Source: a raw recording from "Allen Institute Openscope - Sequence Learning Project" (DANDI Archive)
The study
Head-fixed mice passively watch three 2 s natural clips (A, B, C: greyscale footage of mice) while two-photon microscopy images four visual cortical areas at two depths. Sessions in random order precede and follow training on fixed A-B-C, to ask whether cortical neurons come to predict a learned sequence.

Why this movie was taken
It is one of many recordings, not chosen for its content; a random-order session after three training sessions. Awake female mouse 687158 (132 days, Cux2-CreERT2;Camk2a-tTA;Ai93), V1, 176 µm deep, 4 min into the session. GCaMP6f in upper-layer excitatory neurons brightens when a cell fires. Left: fluorescence; right: dF/F against each pixel's clip median (0 to +48%), so steady brightness is removed. Speckle is noise. Four raw frames averaged, about 0.42 s per frame, 59.32 s; 1.21 µm pixels; smoothed, motion-corrected by the authors. Running speed 0 throughout. Onsets (s): A 6.8, 8.8, 30.8, 44.8, 46.8; B 0.8, 2.8, 12.8, 16.8, 18.8, 22.8, 28.8, 36.8, 42.8, 48.8, 50.8, 54.8; C -1.2, 20.8, 26.8, 32.8, 34.8, 56.8, 58.8; grey 4.8, 10.8, 14.8, 24.8, 38.8, 40.8, 52.8.

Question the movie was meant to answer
Which cells change in fluorescence, when, and is there any consistent relation to the clips or grey screen?

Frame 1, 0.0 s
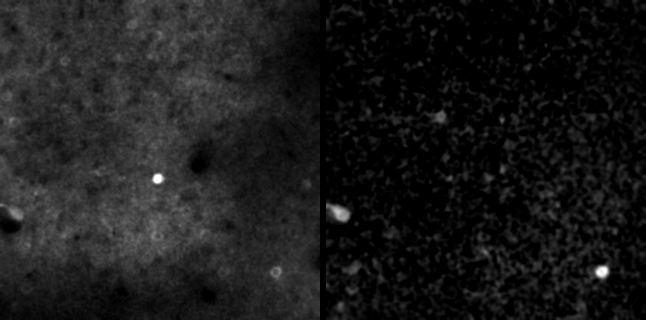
These are layer 2/3 pyramidal neurons of primary visual cortex, embedded in a mesh of their own and their neighbours' dendrites and axons. They receive visual drive from layer 4 as well as recurrent and feedback input, while local inhibition, unlabelled here, normally keeps their firing sparse. Spikes open voltage-gated calcium channels; GCaMP6f binds the incoming calcium and brightens quickly, then fades over several hundred milliseconds, so each flash reports a recent burst rather than single spikes. Because the clips now come in random order after A-B-C training, the session can ask whether a cell follows the picture itself, its learned context, or neither.

The mouse is stationary, about 1.2 s into clip C, and the population is mostly quiet. One neuron is strongly active: its soma, a ring because the indicator is kept out of the nucleus, stands far above its own baseline. A patch beside the dark vessel at the tissue margin is also raised, though vessel or tissue movement could contribute there. The brightest soma, by contrast, is filled throughout and shows almost no dF/F, so it probably overexpresses indicator that has entered its nucleus. The dark gaps are probably blood vessels. One moment cannot link the active neuron to C.

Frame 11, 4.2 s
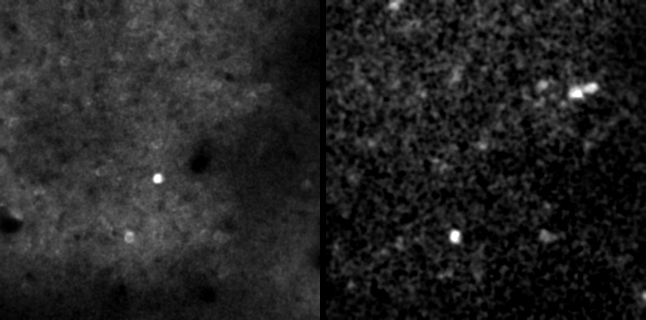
Activity passes between small, mostly different sets of neurons as C gives way to two consecutive B clips, while most of the layer stays quiet. The neuron strongly active during C falls to near baseline by 0.8 s, as GCaMP6f would if its burst had ended. Two other somata rise weakly at that switch, too early to assign to B.

Two upper neurons beyond the central vessel are the first candidates for a link to B. The one nearer the dark margin brightens from 2.1 s, fades, then returns at 4.2 s, about 1.3–1.4 s into each clip. The same moment in the footage may drive it, though two matches could be chance. The other, above the vessel, is silent in the first B but fires strongly at 3.8 s, 1.0 s into the second, and is already fading as the margin cell rises. A third neighbour joins only at 4.2 s. Another soma, below the overexpressing cell, is active from 3.4 to 4.2 s but was silent in the first B, so identical input does not recruit identical cells; adaptation, recurrent input or internal state could explain this.

The patch beside the margin vessel fades over about 3 s while the vessel's lumen hardly changes, so slow calcium decay in a cell on its wall is likelier than movement.

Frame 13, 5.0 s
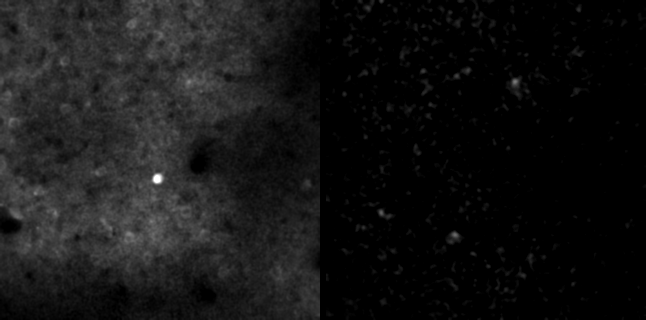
The layer returns to near silence as the second B clip ends and grey begins at 4.8 s. The candidate B neuron near the dark margin stays strongly active at 4.6 s, outlasting its neighbours, then is close to baseline by 5.0 s. The neuron above the vessel and the soma below the overexpressing cell have already lost most of their signal by 4.6 s, so these cells probably stopped bursting while B was still playing, leaving GCaMP6f to release its calcium. Their separate endings suggest a brief overlap in firing rather than a lasting assembly. Another soma, down and to one side, is weakly raised at 4.6 s and gone by the next frame.

The surrounding neuropil also dims, to about 3% below its median by 5.0 s, probably because shared dendritic and axonal activity falls when the footage stops. The tissue texture stays the same, so a shift in depth is not needed to explain it. The faint soma above the vessel, seen for one frame only 0.2 s after the switch, is not yet a convincing grey response.

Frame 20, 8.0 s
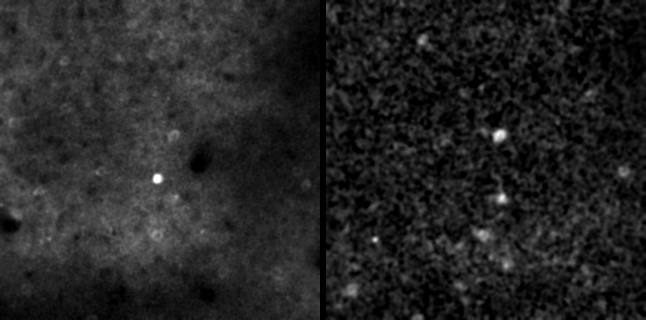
Grey silences the layer only for a while, and clip A then brings it well above its usual level. By 5.9 s almost nothing exceeds its median and the neuropil is about 5% below it, so neither the faint soma above the vessel nor a small one at 5.5 s supports a sustained grey response. The neuropil is already climbing back by 6.3–6.7 s, before A starts at 6.8 s, so part of the recovery is internal, perhaps a rebound once the loss of input is over. During A it rises first toward the far lower corner at 7.2–7.6 s, then across the whole field by 8.0 s, probably as shared visual drive reaches dendrites and axons.

Individual neurons join in turn. One soma in that corner is strong at 7.2 s and mostly faded by 7.6 s, a brief burst followed by GCaMP6f decay. At 8.0 s two other somata rise abruptly, one beside the central vessel and one beside the overexpressing cell, with weaker cells below. They may follow different moments of A's footage, the first an early event and the others one about 1.2 s in. This is A's first presentation here; the next, at 8.8 s, will test both.

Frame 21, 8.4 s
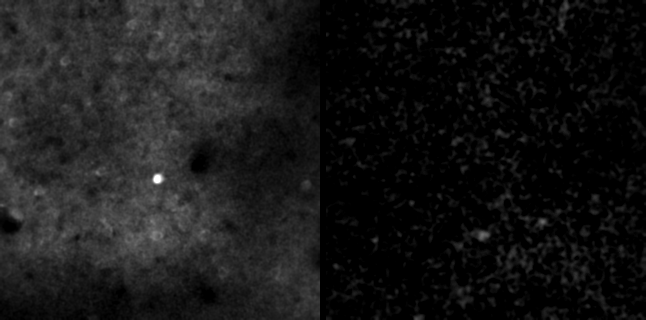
The burst of activity ends within one frame while A is still playing, so the clip's end cannot explain it. The somata beside the central vessel and beside the overexpressing cell keep only about a fifth of their 8.0 s signal, and the neuropil falls from nearly 6% above its median back to about that level. So steep a fall is ordinary in this layer: a typical cell here keeps about a third of its peak one frame later, because GCaMP6f releases calcium quickly enough to lose most of a short burst's signal in 0.4 s. The cells therefore probably fired briefly, shortly before 8.0 s, and then stopped together, through a weaker moment in the footage or local inhibition.

The tissue stays in register and its texture is unchanged, so nothing points to a shift in depth, and the 8.0 s rises stand as real firing.

One soma below the overexpressing cell stays moderately raised, losing only about a third of its signal, so it probably fired longer than the others. All three remain candidates to follow into the second A at 8.8 s.

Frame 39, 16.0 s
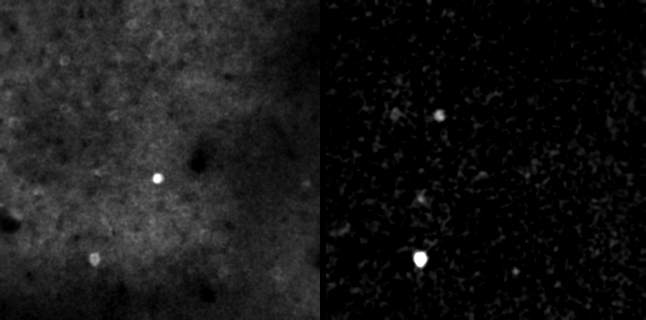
Clip B brings back cells that fired in the previous B, while other bursts fall in A and even in grey. At 9.7 s, 0.9 s into the second A, one upper soma fires strongly and another toward the far lower margin more moderately. At 10.1 s, the matching moment to 8.0 s, the cell beside the overexpressing neuron is weakly raised again but its partner beside the vessel is not, so only the first stays an A candidate. A neighbour of that upper soma dominates at 10.9 s, too soon after A ends to call it a grey response.

In B, the soma below the overexpressing cell and the neuron above the central vessel are active at 13.5 s. The second peaks at 13.9 s, 1.1 s in, and the margin neuron follows at 14.3 s. The pair repeats the order and timing of the second B, so a feature of the footage is now a likelier drive than chance.

A lower soma bursts at 15.6 s, 0.8 s into grey, and still shines as a clear ring at 16.0 s, when a soma above the overexpressing cell also rises. The lower one was silent in the two previous greys, so grey alone does not explain it; recurrent input, internal state or the preceding B might. Grey lowers activity without forbidding bursts.

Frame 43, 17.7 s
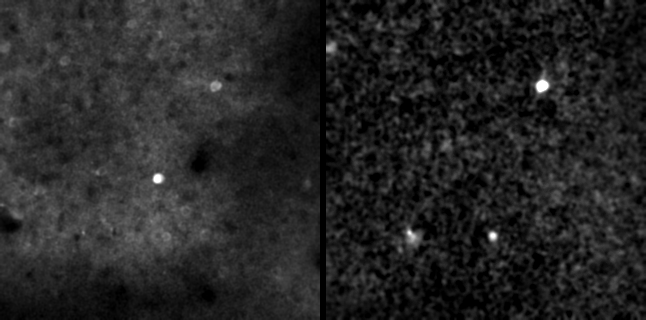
Two grey-period bursts die away, and clip B at 16.8 s recruits its upper neuron again. The lower soma dims stepwise from 16.0 to 17.2 s and is gone by 17.7 s, the graded fall expected when firing has stopped and GCaMP6f is releasing its calcium. The soma above the overexpressing cell peaks at 16.4 s, still in grey, then fades into B, so its residual signal is not a B response.

New cells rise about 0.4 s into B: a soma below the overexpressing cell flashes strongly and halves by 17.7 s, while an upper ring-shaped soma shows for one frame only. At 17.7 s, 0.9 s in, the neuron above the central vessel becomes the strongest. It fired at the same stage of the two previous B clips, so it probably follows a particular feature of the footage.

The neuropil, already back near its median late in grey, climbs to almost 6% above it in B, as at A's onset. The field stays in register, so shared visual drive to dendrites and axons is the likely cause.

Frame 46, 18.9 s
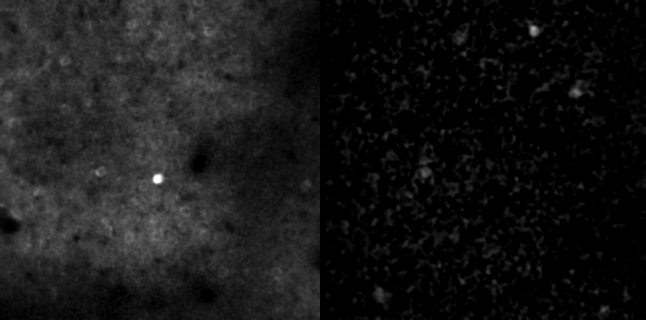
Firing passes along upper layer 2/3 neurons late in B, in the same order as before. The neuron above the central vessel, leading at 17.7 s, stays strong at 18.1 s, then falls to a faint residue at 18.5 s. Its neighbour toward the dark margin and a higher soma start weakly at 18.1 s and become the strongest cells at 18.5 s. The margin cell's rise, about 1.3 s into B, falls at the same site and stage as in the earlier B clips, and the cell above the vessel again leads it by about one frame. The two are probably tuned to successive parts of the footage. Recurrent drive could help, but the margin cell fired without its partner in the first B.

By 18.9 s both leaders are weak and the neuropil is slightly below its median. This is only 0.1 s into the second B, before visual input could have built up again, so neither the loss nor a new moderate soma near the upper edge can be called a response to it. Waning drive at the clip's end and GCaMP6f decay are enough to explain the fall.

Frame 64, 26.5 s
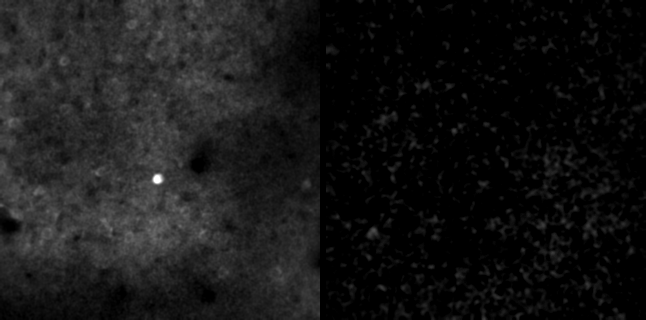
Clip B repeatedly drives its upper pair, and clip C now shows a strong cell of its own. The neuron above the central vessel leads at 19.8 s, 0.9 s into B, and at 20.2 s it, the margin neuron and a third upper soma are all strongly active. In the next B the same handover returns: the neuron above the vessel at 24.0 s, then the margin neuron at 24.4 s. A recurring feature of the footage is clearly likelier than chance.

Between them, C recruits others. At 21.9–22.3 s, 1.1–1.4 s into C, the soma above the overexpressing cell doubles its fluorescence. It also burst in grey at 16.4 s, so C is not its only trigger.

At 24.0 s a soma below the overexpressing cell bursts hard enough to show its dendrites, probably through calcium entry as spikes propagate back into them. It fired in two earlier B clips but was silent at 20.2 s, so B alone does not determine its firing.

By 25.2 s, 0.4 s into grey, somata and neuropil have fallen below median almost everywhere, as expected when visual drive ends. The neuropil climbs back by 26.5 s, before C starts, so C cannot be the cause; as in earlier greys, recovery is probably internal.

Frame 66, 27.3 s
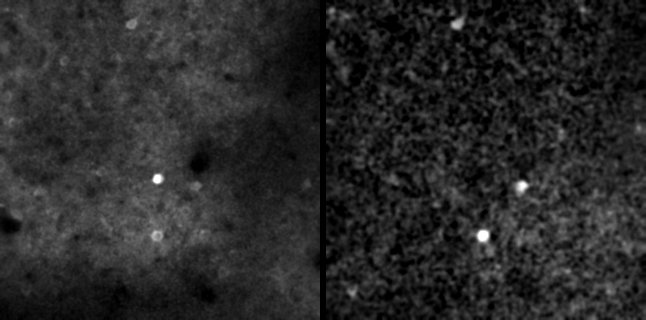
Clip C reactivates the cortex after grey, and a few neurons respond far more than the rest. At 26.9 s, around C's onset, only weak somata rise, including one above the overexpressing cell that is gone by the next frame, so C need not have driven them. By 27.3 s, about 0.5 s in, different cells lead: a soma directly below the overexpressing cell becomes a bright ring within one frame, and one beside the central vessel rises strongly. An upper soma, already visible as a faint ring, also brightens.

The neuropil jumps to about 7% above its median, as after grey gave way to A and B, suggesting that returning visual drive matters more here than clip identity.

The lower cell is not the one that burst in B at 24.0 s, which lies about 35 µm away. It did rise weakly in the first A, so it is unlikely to be exclusive to C, and none of the three responded clearly early in the previous C. The next C, at 32.8 s, can test these early responders.

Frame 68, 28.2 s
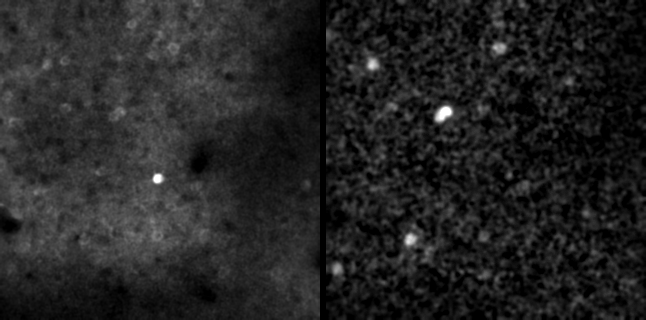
Clip C's early responders give way to a second group within about 0.4 s, so the layer follows C with a relay of brief bursts rather than one sustained ensemble. By 27.8 s the lower ring-shaped soma and the cell beside the central vessel keep only about a third of their signal or less, as if firing stopped early and GCaMP6f is releasing its calcium. The neuropil eases a little but stays well above its median through 28.2 s, so shared drive to dendrites and axons continues beneath the changing somata.

At the same time, somata above the overexpressing cell and near the upper margin begin to rise. By 28.2 s, 1.4 s into C, the first site is the strongest, and its raw signal resolves into two touching neurons. One of them is the cell that burst at 1.1–1.4 s in the previous C, so it is now a real C candidate, though weaker this time. One of the upper-margin pair strengthens as its partner fades, while further cells join. Adjacent neurons may share input, but signal bleeding between them could mimic co-firing. The next C can test this order.

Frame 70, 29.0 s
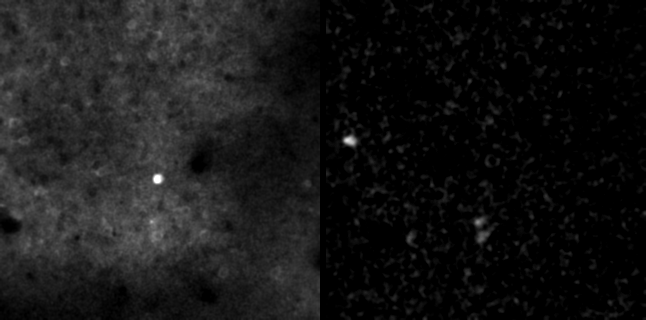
The second group of C responders falls silent before C ends, and the layer crosses into B almost quiet. The touching pair above the overexpressing cell drops from the strongest signal to a faint residue by 28.6 s and is gone by 29.0 s. That is the pace at which most cells here fade, so both probably just stopped firing while GCaMP6f released its calcium.

The neuropil falls from more than 5% above its median to about 1% above at 28.6 s, then slightly below at 29.0 s. A similar drop came late in A and at the earlier B-to-B switch, so shared drive may wane toward clip endings before the next clip's input arrives.

A soma near the lateral margin, distinct from a weak one at 28.6 s, leads at 29.0 s, with two weaker neighbouring spots below the overexpressing cell. The margin soma also rose at 22.7 s and stayed raised at 23.1 s, as the previous C gave way to B, so a late moment of C may drive it. Only 0.2 s into B, none of these is yet a B response.

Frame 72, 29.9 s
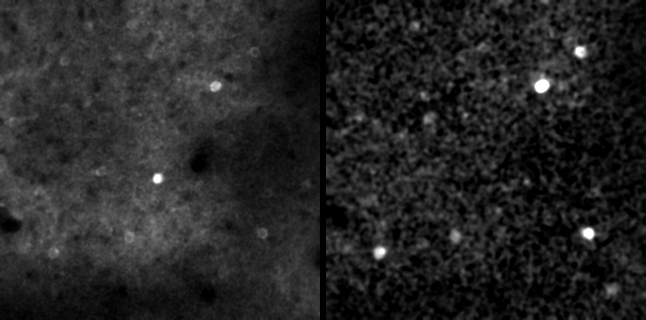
Clip B re-engages the cortex directly from C, so a grey pause is not needed for the onset volley. By 29.4 s, about 0.6 s into B, the neuropil rises from below its median across most of the field, reaching about 6% above it at 29.9 s, probably as shared visual drive returns to dendrites and axons. The lateral-margin soma and the spots below the overexpressing cell lose most or all of their signal, so they were not sustained B responders.

One soma on the upper lateral side fires strongly at 29.4 s and keeps only a faint residue by 29.9 s. Four other widely spaced neurons then stand out, two on the upper side toward the dark margin and two in the lower tissue. The strongest, above the central vessel, is the same neuron that fired in the five previous B clips, again about 1.1 s in, when its fluorescence more than doubles. A recurring feature of B's footage is therefore its most likely drive.

The other three are less regular: one of the lower cells was weakly active a second into the B at 18.8 s, and the remaining two have not stood out strongly in B until now.

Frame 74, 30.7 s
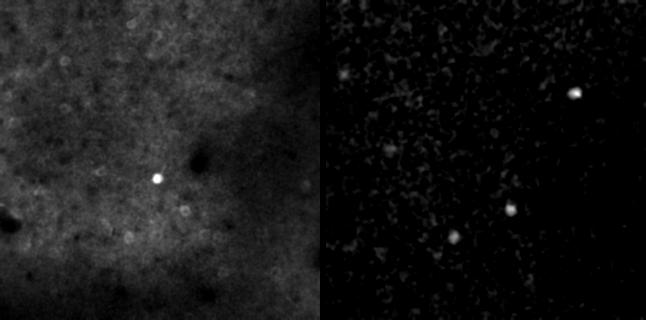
Late in B, firing passes between the two upper neighbours in a now regular order. The neuron above the central vessel loses much of its signal by 30.3 s as its neighbour toward the dark margin becomes the leader, 1.5 s into the clip; by 30.7 s only the neighbour clearly remains, fading. The same two sites have handed over in this direction, within about half a second, in six B clips in a row. They probably prefer successive features of B. One driving the other is less likely, because a delay of about 0.4 s is far longer than a synapse needs and the margin cell fired without its partner in the first B.

The soma below the overexpressing cell that was active in several earlier B clips peaks at 30.3 s, then fades gradually, as GCaMP6f does after a burst. Another, beside it toward the vessel, emerges at 30.7 s, too near the switch to A to assign to either clip.

The neuropil sinks slightly below its median by 30.7 s, another late-clip drop. The field stays in register, so waning shared drive is the simplest explanation.

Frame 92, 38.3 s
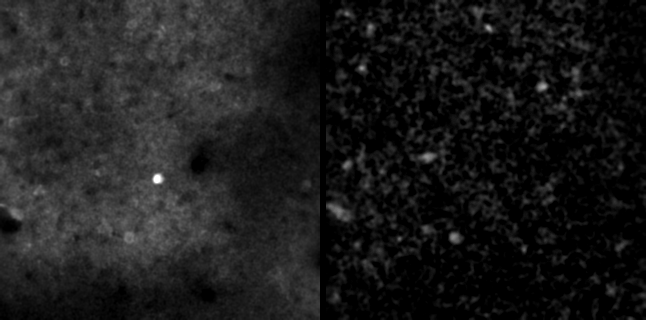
Clip C again drives the cell above the overexpressing neuron, and clip B again drives the neuron above the central vessel. In A, the upper soma of 9.7 s returns weakly at 31.6 s, 0.8 s in, and the cell beside the overexpressing neuron at 32.0 s, 1.2 s in, as in both earlier A clips, which makes both A candidates.

In C, the early responders of 27.3 s are nearly absent at 33.2 s. At 34.1 s, 1.3 s in, the cell above the overexpressing neuron doubles its fluorescence. It is quiet 1.0 s into the immediate repeat but rises about a third as much at 36.2 s, 1.4 s in, so repetition may weaken it, perhaps through adaptation.

In B, a soma directly below the overexpressing cell is raised at 37.0 s, too early to assign. The neuron above the vessel fires strongly at 37.9 s, 1.1 s in, and the margin neuron follows only faintly at 38.3 s, so one can be recruited with little of the other. The soma that peaked at 30.3 s is moderately active at 38.3 s.

The margin-vessel patch brightens at 32.4 and again at 37.9–38.3 s and fades slowly while the lumen stays as it was, favouring calcium in a cell on the vessel wall.

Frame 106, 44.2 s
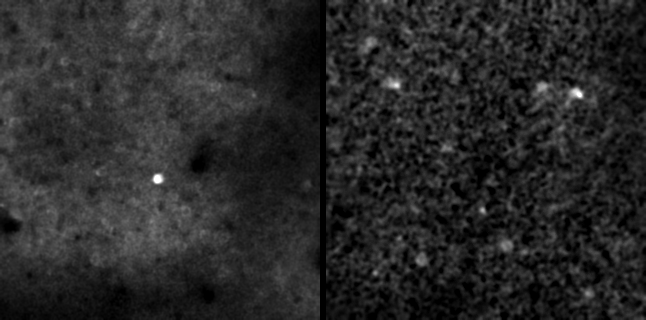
Uninterrupted grey quiets the layer without silencing it, and B then recruits its upper pair in the usual order. The neuropil sinks about 5% below its median by 39.1–39.5 s, then recovers while the screen is still grey. At 39.1 s only a lower lateral soma stands out; it dims, then is raised again from 40.4 to 41.2 s, so it probably fires repeatedly without clip input. Different somata lead at 41.2 and 42.1 s, which points to internally generated activity.

The overexpressing neuron also bursts: at 40.4 s its rim and proximal processes brighten more than its centre, the two are nearly equal at 40.8 s, and a filled soma then fades over 2–3 s. Calcium may reach the nucleus slightly later, and abundant indicator may slow its clearance.

B brings little firing by 43.3 s, so the onset volley is not reliable. At 43.8 s, 1.0 s in, the neuron above the central vessel fires strongly; at 44.2 s it is fading as the margin neuron takes over and the neuropil rises by 7%. The lower candidate from 38.3 s does not return. The pair follows B dependably, while cells such as the lower one join only in some presentations.

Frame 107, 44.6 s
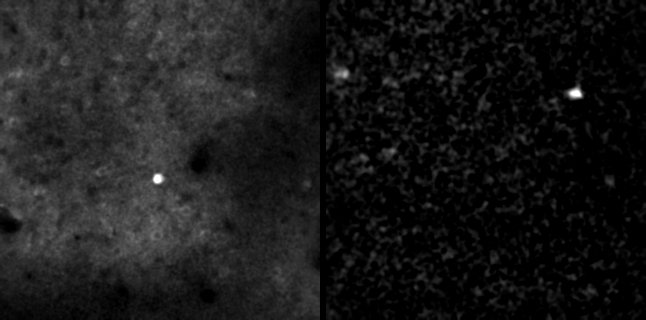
The late B neuron near the dark margin keeps firing through the final part of the clip while the rest of the layer quiets around it. At 44.6 s, 1.8 s into B, its soma is brighter than at 44.2 s. GCaMP6f decay alone would have dimmed it, so the cell probably fired again in between. A short proximal process also shows, consistent with calcium entering its dendrites.

The neuron above the central vessel, which led at 43.8 s, falls to near baseline, so the margin cell again follows and outlasts its partner. The order is the same as in every earlier B clip in which both fired.

The neuropil drops from 7% above its median to about that level, and most of the weaker somata disappear with it. As this comes late in the clip with the field still in register, shared visual drive is probably waning, and the margin cell's rise against that fall shows that its input is its own. A soma near the opposite lateral edge appears just before A begins, so A need not have driven it.

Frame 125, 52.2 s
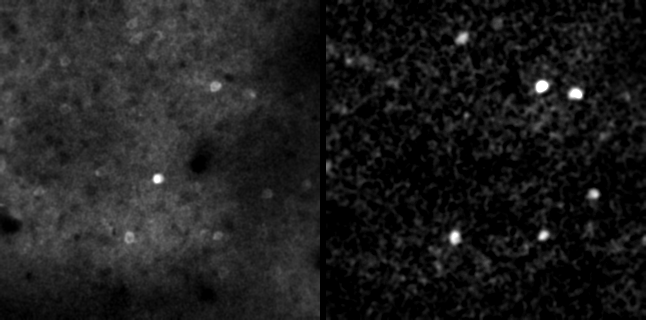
Clip B recruits its upper pair in both of two consecutive presentations, as it has in nearly every B so far. At 49.6 s, 0.8 s into B, the neuron above the central vessel fires strongly while its margin neighbour is quiet; the margin cell takes the lead at 50.5 s, and by 50.9 s both keep only faint traces. In the repeat the first fires again by 51.7 s and both are strongly active at 52.2 s. The pair prefers different but overlapping moments of B, and immediate repetition does not silence it, so adaptation is not uniform.

The soma below the overexpressing cell is active in both B clips too, joined by others mainly in the second.

Clip A drives other cells. At 45.9 s, 1.1 s in, the layer is nearly silent and its neuropil about 4% below median, so the cell beside the overexpressing neuron misses this A. In the repeat, an upper soma fires strongly at 47.5 s, 0.7 s in, at the site active at the same stage of A at 9.7 and 31.6 s, and remains the best A candidate. The far-lower-corner soma at 47.1 s lies about 50 µm from the early A cell of 7.2 s, so that cell has not returned.

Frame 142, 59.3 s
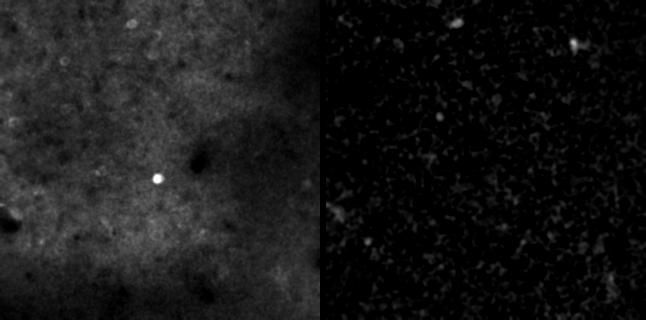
Clips B and C each call back their own cells. The strong pair of the previous B is gone by 53.4 s, 0.6 s into grey, as a different lateral soma fires and the neuropil sinks about 5% below its median. At 54.7 s other somata are active, so grey again permits spontaneous firing. Neuropil on the far side is already recovering just before B, so B alone cannot explain its greater rise at 55.5 s.

The lower soma is active from 0.7 s into B. The neuron above the central vessel is only weakly raised at 56.0 s, then the margin neuron fires strongly at 56.4 s, 1.6 s in, and is fading at 56.8 s. The order holds although the first cell's response is small, so the margin cell does not depend on a strong burst from its partner.

From 57.6 to 58.5 s, 0.8–1.7 s into C, the cell above the overexpressing neuron bursts, nearly tripling its fluorescence at its peak. It has now fired in every C shown past its first second. It keeps only a trace at 59.3 s, as GCaMP6f decay predicts. Of the early C responders only the upper one is raised in the repeat, and it peaked at 58.9 s, too soon after onset to be driven by it. Learned prediction cannot be judged from one random-order minute.

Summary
Layer 2/3 pyramidal neurons combine visual, recurrent and feedback input, while inhibition probably keeps their firing sparse. GCaMP6f reports recent bursts. Over 59 s, small sets of neurons fired briefly against a mostly quiet layer, although the mouse never ran. Most cells fired irregularly, but a few returned at the same moment of the same clip: two upper neighbours in B and one soma above the overexpressing cell in C. Grey permitted isolated bursts, such as a lower soma at 15.6–16.4 s and the overexpressing neuron at 40.4 s. The neuropil fell 3.5–5.4% below its median within about 1 s at all six changes from a clip to grey and recovered before the next clip; in B it rose on average to about 1.4 s and then fell. The field stayed in register with steady texture, so these swings need no depth shift.

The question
Yes, for a few cells. The neuron above the central vessel responded in 11 of 12 B clips, weakly in the last, and peaked 0.8–1.3 s in. The margin neuron responded in all 12, faintly at 38.3 s, and peaked 1.4–1.8 s in. Neither rose in A, C or grey beyond residue from a preceding B. The C cell fired in all five C clips shown past their first second, peaking 0.8–1.4 s in, was fading from another at 0.0 s, and otherwise burst only in one grey (16.0–16.8 s). The soma below the overexpressing cell joined most but not all B clips. For A there are candidates only: an upper soma fired 0.7–0.9 s into three of five A clips but also late in three C clips. No cell responded to grey consistently. In recordings of this mouse a day earlier and a day later, cells at the matching sites again preferred B, C and A respectively, though less regularly a day later. In other mouse V1 work too, responses to a repeated movie are sparse episodes, precise in time but variable in gain [PMC8397750]. Learned prediction cannot be judged.

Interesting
1. The upper B pair hands over in a fixed order: in all 11 B clips with both cells above baseline, the cell above the vessel peaked one or two frames before the margin cell. They probably prefer successive features of B. One driving the other is unlikely, since the margin cell fired alone in the first B and strongly after a weak partner at 56.4 s. Sure of the order, fairly sure of the cause. Play B reversed, and stimulate one cell optogenetically.

2. The overexpressing neuron still bursts, its rim leading its centre slightly before the filled soma fades over 2–3 s. Strong calcium buffering or nuclear indicator may slow its signal; in other cortex, nucleus-filled GCaMP cells have slower transients [PMC9699699]. Fairly sure of the slow fade, unsure of the cause. Compare filled and ring-shaped cells with simultaneous electrical recording and a nuclear marker.

3. The C cell also burst 1.2–1.6 s into the grey that followed B at 14.8 s, close to when it would have fired had C come next, as in training. It did not do so in the other four greys after B, so chance spontaneous firing is as likely as expectation. Very unsure. Count its bursts in many greys after B, A and C, before and after training.

